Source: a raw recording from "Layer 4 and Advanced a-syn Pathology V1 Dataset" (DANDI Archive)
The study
Alpha-synuclein preformed fibrils (PFFs), which seed Lewy-like aggregates, were injected into mouse primary visual cortex (V1), and neuronal calcium was imaged there in vivo. The collection was made to follow activity in layer 4 (Scnn1a-Cre:GCaMP8s mice, 3-6 months after injection) and at an advanced stage (Thy1-jRGECO1a mice, 11-13 months).

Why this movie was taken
It is a visual stimulation run (labelled DG, read as drifting gratings; stimulus times not stored) in live mouse 1780, V1, 300 µm deep, 3 months after injection. Whether this mouse got fibrils or was a control is not stated. Two-photon imaging of GCaMP8s, mainly in layer 4 excitatory neurons; it brightens when they fire and does not label aggregates. Left: fluorescence, fixed contrast. Right: same field, dF/F above each pixel's 30th percentile in this clip, black 0% to white +74%; fine speckle is noise, embossed edges are tissue motion. Excerpt of a 1500-frame run at 10 Hz: 600 raw frames, 4 averaged per movie frame (about 0.4 s each), 150 frames, 0-59.6 s of clip time. Rigidly aligned and smoothed; bleaching not corrected. Scale not recorded; the view may be rotated or mirrored.

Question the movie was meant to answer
Which cells in this field change in calcium signal during the run, when, and are changes shared or separate?

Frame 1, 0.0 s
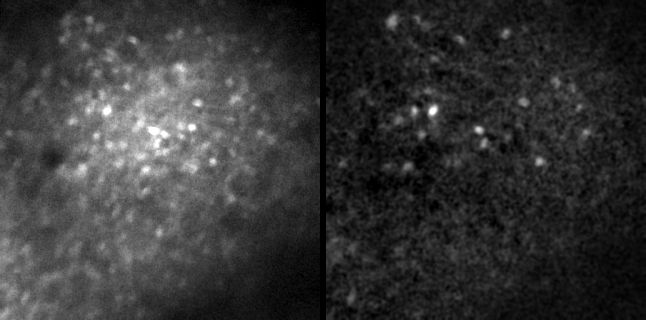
The system is the input layer of mouse primary visual cortex. Layer 4 excitatory neurons receive visual drive from the thalamus, amplify it through recurrent connections under local inhibition, and pass it mainly to layers 2/3. When one fires, calcium enters through voltage-gated channels and binds GCaMP8s, so its soma brightens quickly and fades over some hundreds of milliseconds as calcium is cleared. In mouse V1, neurons preferring different grating orientations are intermingled, so a grating normally recruits a scattered subset. Fibril-seeded alpha-synuclein could disturb synaptic release or excitability, but this animal's treatment is unknown and aggregates are unlabelled; the run can show only who fires, when, and with whom.

At the start the population is sparsely active. Many small somata are visible in fluorescence, crowded in the upper and central tissue, yet only about a dozen or so stand clearly above their own baseline. One neuron is strongest, with a weaker active neighbour beside it, and a close pair is raised near the centre; most surrounding cells are quiet. Several bright somata show little dF/F, so resting brightness probably reflects indicator level or sustained calcium rather than current firing. The diffuse haze is probably neuropil and out-of-focus cells, and the dark patch a vessel. Whether a grating is on cannot be told.

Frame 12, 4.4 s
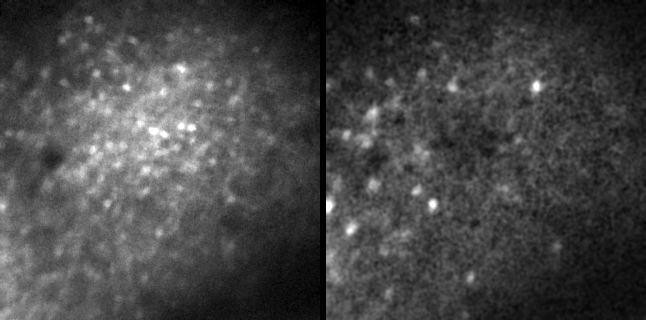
The active subset turns over: the neurons that led at the start fall silent while others take over one after another. The strongest early cell and the central pair decay over about 2 s, probably as firing stops and calcium is cleared. By 0.8 s a neuron cut by the field's edge and another on the far side of the field have switched on, and both stay high to 4.4 s. That outlasts a single GCaMP8s transient, so they are probably firing repeatedly. Two cells below the vessel build up more gradually from about 1.6 s, one rising sharply by 3.6 s, while an upper cell peaks near 2.8 s and fades. These staggered time courses argue for largely separate drive, perhaps different tuning.

By 3.6-4.4 s several cells near the vessel join in and the surrounding haze rises. Total fluorescence first dips by under a tenth at 2.4 s and rebounds by 2.8 s. The silent tissue keeps its fine structure through this swing, so shared neuropil activity is a better reading than a focus shift, although tissue does move slightly at 3.6 s.

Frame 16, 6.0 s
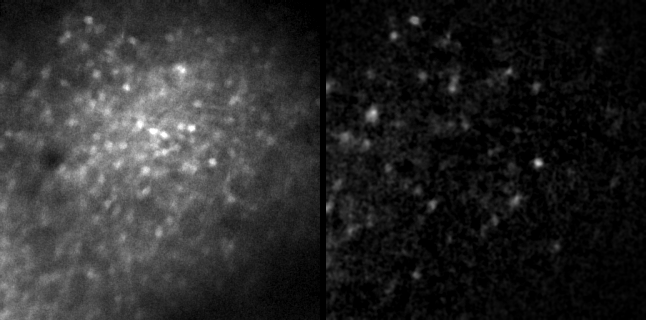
The active subset hands over again: the cells leading at 4.4 s wind down while others take their turn. The far-side neuron is much weaker by 5.6 s, and the edge cell holds to about 4.8 s before declining. The cells below the vessel fade more gradually over about 1.5 s, probably because firing tapers rather than stopping at once. Against this decline, a neuron above the vessel, already building, jumps at 4.8 s and stays high to 5.6 s, so it probably keeps firing. Two neighbours near the upper tissue margin rise together and both peak at 5.6 s. A neuron right of centre builds from 4.8 s and is strongest at 6.0 s. Close cells are therefore not always independent: this small group shares its rise within about a second, which could reflect common input.

The haze thins from 4.4 s and falls back by 6.0 s as the right-of-centre neuron brightens. That cell's rise is therefore its own. Fading neuropil input is a sufficient explanation for the fall, since nothing here shows a loss of focus.

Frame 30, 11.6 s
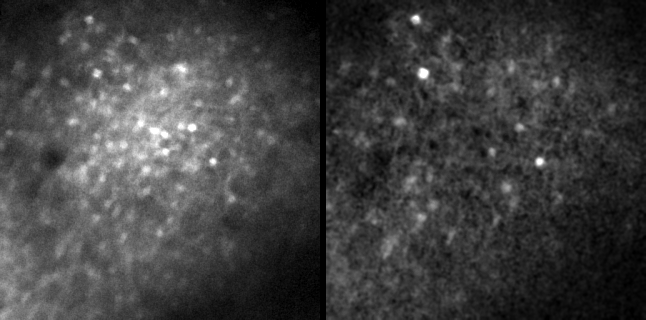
Individual neurons now fire in repeated bouts, and some of these bouts recur at a regular interval. One upper-margin neuron, active at 1.6 and 5.6 s, peaks again at 9.6 s, so its bouts are 4 s apart. The neuron right of centre, strong at 6.0 s, falls nearly to baseline by 6.8 s, is strongly active again at 9.2-10.0 s, dims at 10.8 s and is bright once more at 11.6 s. GCaMP8s clears within such gaps, so these are probably separate bursts. Two close cells below it overlap but lead in turn, one at 7.2-8.0 s, the other by 8.4-9.6 s, and both have faded by 11.6 s. A neuron above them comes up at 9.6 s and stays moderately raised, suggesting sustained firing.

The other upper-margin neuron peaks at 11.6 s, when a previously quiet neuron below the pair switches on sharply, so not every cell follows the same interval. The 4 s recurrence suggests a returning stimulus, though spontaneous rhythm is possible this early.

The haze nearly vanishes at 6.8 s, recovers by 7.6 s, dips at 8.0 and 10.8 s and rises again at 11.6 s, probably in part through shared neuropil input.

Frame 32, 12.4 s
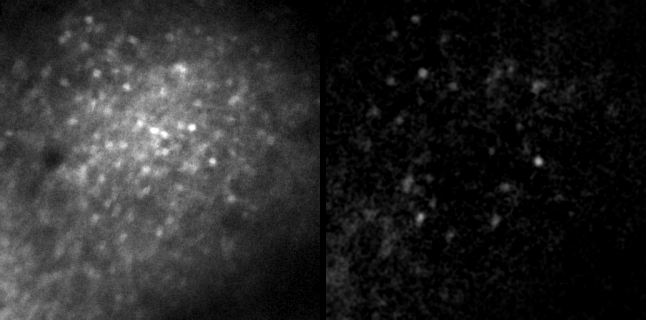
The latest bursts end at different rates while one more neuron joins. The newly recruited cell below the upper-margin pair and the margin neuron above it, both strong at 11.6 s, fade in steps through 12.0 and 12.4 s. A loss over 0.8 s fits calcium clearance after a brief burst. The neuron right of centre still stands far above its surroundings at 12.4 s, so much of its apparent dimming may come from the falling background, and it probably kept firing longer. A cell in the group below the vessel moves the other way, brightening at 12.0 s and remaining distinct at 12.4 s. Its rise against the others' decline again argues for separate drive.

The haze thins at 12.0 s and is nearly gone over most of the field by 12.4 s, persisting faintly in the tissue far below the vessel. Total fluorescence has only returned to its usual low level, so this is the end of a pulse of shared signal rather than silencing of the whole population. Waning neuropil input is the simplest cause; a small tissue shift cannot be excluded.

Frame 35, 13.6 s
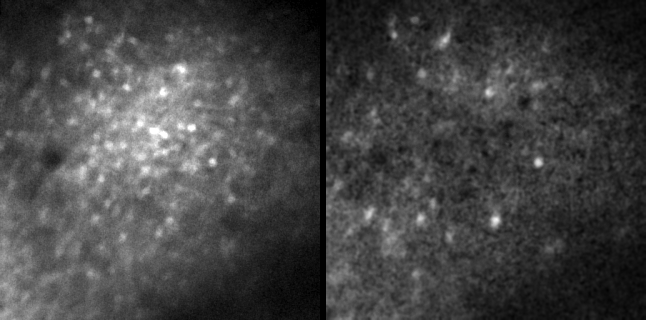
Several neurons rise together at 13.6 s, while others join at their own pace. The cell below the centre, the second of the close pair that fired near 9 s, jumps at 13.6 s to the strongest level in that region. An elongated upper-margin signal appears in the same frame; it could be a soma with calcium in a proximal dendrite, though motion smear is possible. The upper-margin neuron that fired at 1.6, 5.6 and 9.6 s rises again too, exactly 4 s after its last bout. The right-of-centre neuron dims at 13.2 s and recovers by 13.6 s. This joint rise, on time for a 4 s interval, suggests that these separated cells share a periodic drive, perhaps the visual stimulus.

Other cells are staggered around it. A neuron directly below the vessel, not distinct at 12.4 s, emerges by 13.2 s and is strong at 13.6 s, whereas its neighbour, already raised at 12.4 s, changes little. A neuron above the centre builds gradually.

The haze returns field-wide from 13.2 s, as expected if local neuropil shares the drive.

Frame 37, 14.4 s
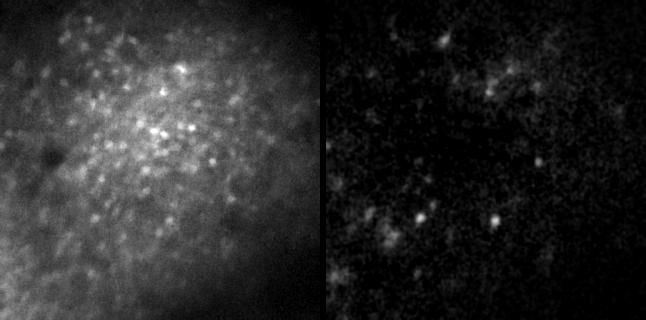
The active neurons now separate into those that keep firing and those that wind down. The cell below the centre strengthens to 14.0 s and is still strong at 14.4 s, so its burst probably continued beyond a single brief event. A neuron between it and the cells below the vessel brightens at 14.0 s and nearly holds that level as the background falls away, which points to real added firing. In contrast, the right-of-centre neuron and the cell directly below the vessel stay bright to 14.0 s, then drop by 14.4 s. The right-of-centre cell appears to lose more than its surroundings, so its firing probably eased too.

The elongated upper-margin signal peaks at 14.0 s and persists at 14.4 s, making a momentary motion smear less likely; soma plus proximal dendrite remains possible.

The haze falls back within 0.4 s, mostly after 14.0 s, ending a pulse that began with the joint rise of the cells. Neuropil sharing their periodic drive would produce this. A diffuse patch below the vessel survives, perhaps local neuropil or out-of-focus cells.

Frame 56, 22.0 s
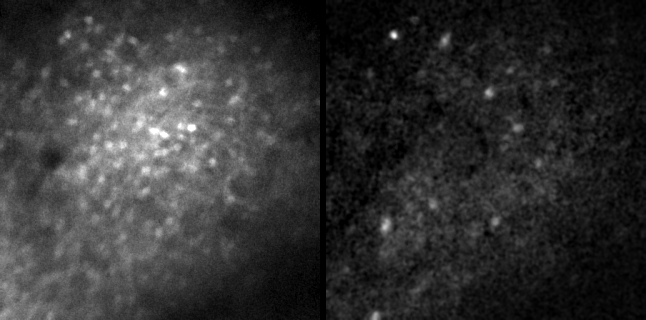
The population falls into a lull, then fires in two brief shared pulses about 4 s apart. From 15.2 to 16.8 s nearly all cells and the haze are low. At 17.6-18.0 s many separated neurons rise together: the cell below the centre, its neighbour toward the vessel, the elongated upper-margin cell, the periodic upper-margin neuron and two upper cells. By 18.4 s the haze has gone and only an upper cell, the cell below the centre and its neighbour stand out, good evidence for real somatic firing. After another low point at 18.8 s a second pulse builds, and the periodic upper-margin neuron becomes the most active cell at 21.6-22.0 s. The timing continues its 4 s series, so a repeated stimulus is the likeliest drive.

Cells differ within this frame. The neighbour of the cell below the centre fades after 18 s and is faint by 22.0 s, while the cell beside it rises at 20.8 s and stays moderate. A cell below the vessel emerges at 19.6 s and is strongest at 22.0 s. A bright soma above the centre also rises, and the right-of-centre cell returns weakly. Haze follows both pulses, consistent with neuropil sharing their drive.

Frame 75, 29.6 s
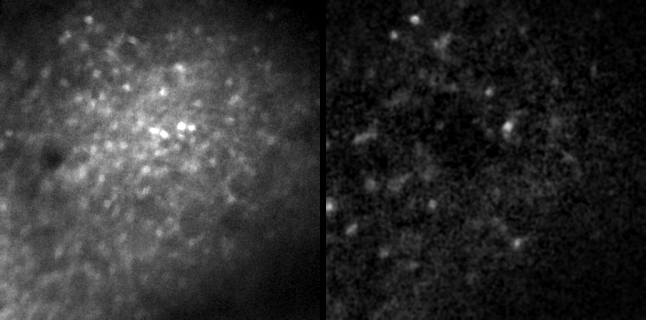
The population keeps rotating through small subsets, with a broad shared pulse at 25.6-26.0 s. At 23.2 s the soma above the centre stands out almost alone, then weakens, so its burst probably ended. By 24.0-24.4 s the upper-margin pair has switched leaders, and three cells between the centre and the cells below the vessel are active together.

At 25.6-26.0 s the cell below the centre and the elongated upper-margin cell jump from low levels to among the brightest in the field, the new upper-margin leader surges again, and the haze is nearly at its highest so far. This is again about 4 s after the last pulse, supporting a common periodic drive. The cell below the centre is still distinct at 27.2 s, then sinks despite returning haze, so its firing probably stopped. The cell below the vessel persists to about 26 s and is faint by 28.4 s.

By 28.4 s one neuron of a bright pair just above the right-of-centre cell switches on and stays strong to 29.6 s. A streak beside the vessel, strong at 26.0 s and again near 28.4 s, could be an active dendrite or tissue movement.

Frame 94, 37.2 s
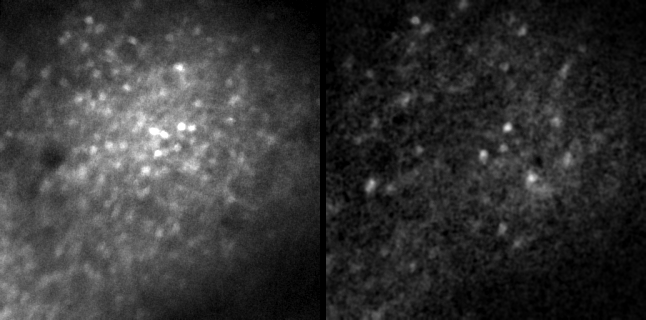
One neuron of the bright pair just above the right-of-centre cell fires in a second, longer bout while others change around it. It weakens to a low level by 31.2-32.0 s, is the strongest cell at 33.6 s, and stays high, easing only partly from 35.6 s. It stands out even when the haze falls away at 36.0 s, so sustained somatic firing is likely. The right-of-centre cell itself, so active early in the run, now stays at baseline. Smaller neighbours also rise at 33.6 s, but embossed edges then make tissue movement a rival to shared drive.

The upper-margin pair swaps leaders again: one cell is bright at 33.6 s, its usual 4 s phase, and faint by 34.8 s, when its partner leads. The lower-tissue cell raised at 29.6 s persists to 33.6 s, when a close neighbour joins; both then weaken.

By 37.2 s, three separated somata become prominent: one below the vessel, two below the centre, none of them the cell below the centre that pulsed earlier. Their overlap could reflect common drive or coincidence. The diffuse signal around one may be local neuropil.

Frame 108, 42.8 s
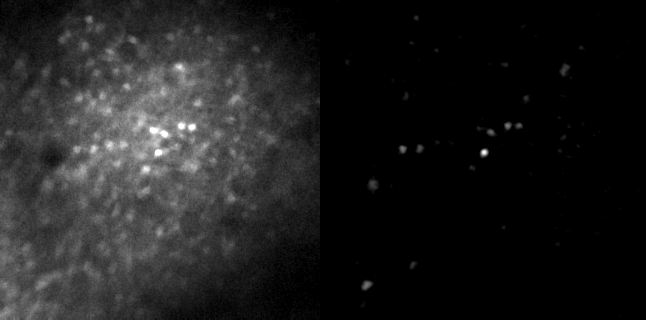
A soma just below the centre surges and joins an already active neuron, then keeps firing after that neuron fades. The neuron of the bright pair above the right-of-centre cell has been strong since 33 s, so when the soma below the centre climbs steeply between 37.2 and 37.6 s the two overlap rather than start together. The first declines from about 40 s, but the second is still the strongest cell at 42.8 s. About 5 s of raised signal outlasts single-transient clearance, so it probably fired repeatedly. Their separate onsets and durations argue for separate control. The other cell below the centre, with its diffuse surround, is lost by about 39.2 s.

The cell below the vessel dips, then peaks around 39.2-40.0 s as a neuron toward the centre switches on and stays very strong to 40.8 s; both then fade gradually. That neuron's neighbour stays only moderately raised. By 42.0 s both cells of the bright pair are similarly active.

At 42.8 s the haze falls away again, yet a far lower-tissue neuron that brightened at 42.0 s holds its level, supporting real firing.

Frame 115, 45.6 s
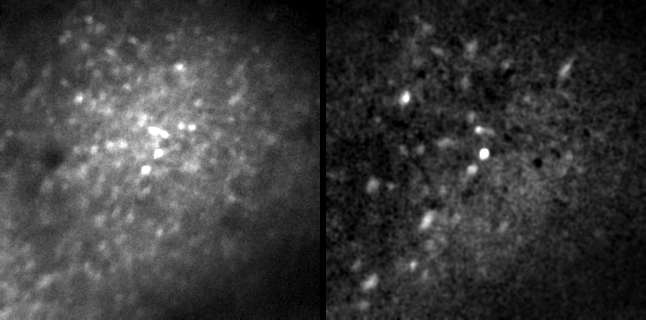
One neuron keeps firing while the group around it reshuffles. The soma below the centre stays strong even at 43.2 s, when nearly all other signal vanishes, and is brighter still by 44.8-45.6 s. Nearly 8 s of raised calcium probably means repeated firing. Its close neighbour emerges at 43.6 s and builds, while the bright pair above the right-of-centre cell fades and is lost by 44.8 s. The pair also dims in raw fluorescence as the background returns, so its firing probably eased. The right-of-centre cell itself stays silent, dark against its surroundings at 45.6 s.

The adjacent central pair changes leader by 44.8 s, again showing separate timing. Farther out, a neuron above the vessel climbs from 44.0 s to a strong signal at 45.6 s, as does an elongated cell in the lower tissue; the signal just beyond that cell peaks near 44.4 s and weakens.

The haze returns over about 2 s, lower tissue first, then beyond the bright pair. This uneven recovery could reflect local neuropil input or a slow focus tilt.

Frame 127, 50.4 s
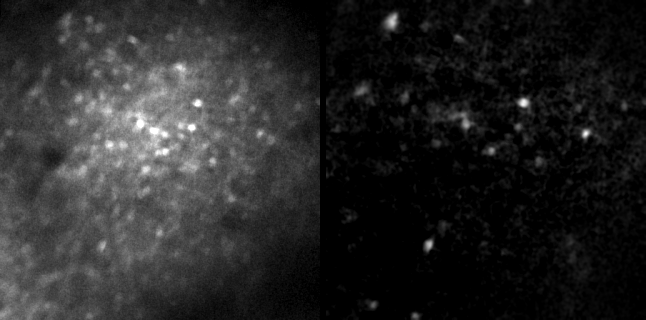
The population changes over near 47.2 s, when many cells rise within 0.8 s just as others end their bouts. Two neurons in the far lower tissue surge at 47.2-48.0 s, the right-of-centre neuron returns after about 20 s of near silence, and the neuron touching the soma below the centre comes up. That soma stays very strong to about 47.6 s and is fading by 48.8 s, so its roughly 10 s of probable repeated firing is ending; its neighbour is the brighter of the two by 49.6 s. The neuron above the vessel, the central pair's leader and the neuron toward the centre beside the vessel, now in a second bout after its burst near 40 s, are all strong at 46.4 s and weaker by 48.4-48.8 s.

Two further upper-margin cells, distinct from the earlier pair, become strong in turn, one at 48.8 s, the other from 49.6 s. A lower-tissue cell active near 44.4 s surges again at 49.6 s. Two neurons, one above the bright pair and one farther from the vessel, strengthen by 50.4 s even as the haze thins, supporting real somatic firing. So broad a change could mark a shift in network state; a small depth change cannot be excluded.

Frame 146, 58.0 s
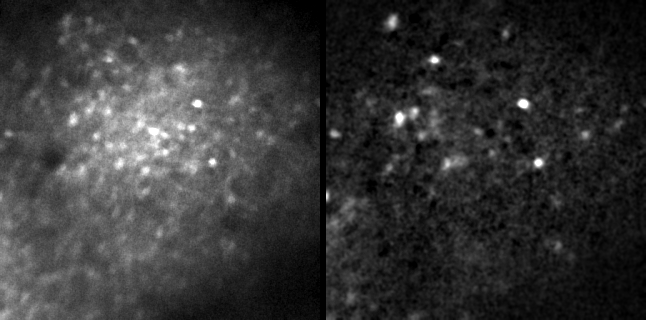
Firing passes from one scattered set of neurons to another, ending in a near-joint rise at 57.2-58.0 s. A soma beside the central pair peaks at 51.6 s and is nearly lost by 54.4 s; the pair's earlier leader is the more visible by 56.8 s. The lower-tissue neuron and the far one also wind down after 51.6 s. The touching neighbour below the centre becomes the strongest cell at 54.4 s, when almost everything else vanishes, then declines to a weak signal by 58.0 s, so its burst has probably ended.

The upper-margin neuron persists throughout, probably through repeated firing. The neuron above the bright pair stays moderately raised, then climbs from 57.2 s with two adjacent cells above the vessel; an upper cell and the right-of-centre neuron peak with them at 58.0 s. The right-of-centre neuron also rose near 49.6 and 53.6 s, so it has resumed bouts about 4 s apart, which favours a shared periodic drive. The haze recovers first on the vessel side, fitting either local neuropil input or focus tilt.

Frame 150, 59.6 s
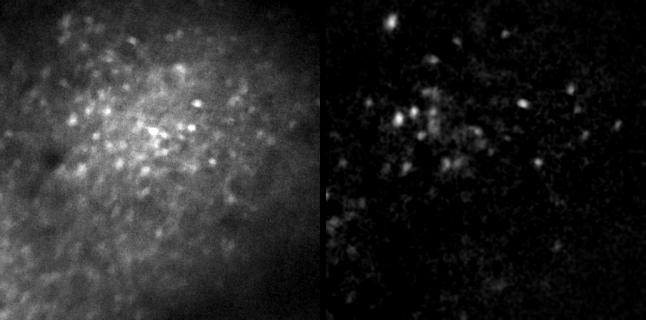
The cells that peaked together near 58.0 s now part, each winding down at its own rate. The upper cell and the right-of-centre neuron both fall to a little over half their peak by 58.8 s; the upper cell keeps falling, while the right-of-centre neuron levels off. The neuron above the bright pair falls later, so its firing probably tapered. The two adjacent cells above the vessel hold on: the stronger eases to 59.2 s then partly recovers, while its partner changes little. The upper-margin neuron persists. Such unequal decays make a purely optical joint rise less likely and leave shared drive at onset likely.

As the haze thins, two cells emerge from 58.8 s and remain, one between the vessel and the centre, one on the far side. A diffuse patch beside the vessel-side pair also persists, perhaps local neuropil or out-of-focus cells; tissue motion at 58.8 s limits certainty.

Across the clip, somatic activity is sparse and differs from cell to cell, but a subset of neurons and the haze recur about every 4 s. That suggests a repeated stimulus, although its times are not stored. Nothing can be tied to alpha-synuclein.

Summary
Layer 4 excitatory neurons take thalamic visual input, amplify it through recurrent connections under inhibition, and pass it mainly to layers 2/3. GCaMP8s reports their firing as calcium enters the soma. From 0 to 59.6 s, sparse sets of neurons brightened, and a subset did so at a regular interval of about 4 s. One upper-margin neuron peaked at 1.6, 5.6, 9.6, 13.6, 17.6 and 21.6 s; the cell far below the centre and the right-of-centre neuron often joined it, with shared pulses near 14, 18 and 26 s. Others followed their own course: from about 37.6 to 48 s one soma just below the centre stayed bright, probably through repeated firing. Near 47 s the active set changed broadly, and several cells rose together by 58.0 s, then decayed unequally. The haze also carried the 4 s period. The same mouse's spontaneous run at this depth lacks that haze rhythm, while its grating run at 400 µm has it. In mouse V1 layer 2/3, neuropil responds reliably to moving gratings (PMC5519560), so stimulus-driven neuropil is a likely source. Silent tissue kept nearly the same fine structure in bright and dim phases, so focus shifts alone are unlikely, though slight depth changes remain possible. Nothing can be linked to alpha-synuclein.

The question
Largely answered for which cells and when. Identifiable somata change: an upper-margin neuron leads at 22.0 s, the soma below the centre at 45.6 s, and the vessel-side neurons are prominent at 59.6 s. The right-of-centre neuron is strong at 12.4 s, below its surroundings at 45.6 s and strong again at 58.0 s. Changes are both shared and separate: about a fifth of the active cells (23 of 111) show a clear 4 s component, against 2 of 100 in the spontaneous run, while many others start and stop alone. Cells holding or rising against falling haze, as at 12.4 and 42.8 s, argue for individual firing. The 4 s rhythm probably follows the stimulus cycle, but without stimulus times neither that, tuning nor treatment effects can be established.

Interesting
1. The 4 s recurrence in cells and haze. A repeating grating is the likeliest cause; an internal rhythm is less likely given its absence in the spontaneous run. Confidence is high for the rhythm, moderate for its cause. Stimulus timestamps, or changing the trial interval, would test it.

2. The cells active at 0.0 s resemble those at 57-59.6 s (correlation about 0.6) and not those at 38-46 s. This could be a returning ensemble, a slow change in network state, or the focal plane returning, although silent tissue at the start looks no more like the end than the middle. Confidence is high for the resemblance, low for its cause. Volumetric imaging with a static red marker would separate these.

3. Adjacent somata do not simply alternate. The upper-margin pair peaks together at 5.6 s, but later one leads at 22.0 and 33.6 s and the other at 24.4 and 34.8 s. Different tuning or local inhibition could cause this, but so could different depths. Confidence is moderate for the pattern, low for its cause. Tuning curves and paired recording would test it.

4. The soma just below the centre stays raised for about 10 s. Repeated firing, slow calcium clearance or altered excitability could explain it. Confidence is moderate that it was active, low on mechanism. Targeted electrophysiology, with later aggregate staining in known fibril and control mice, would help.

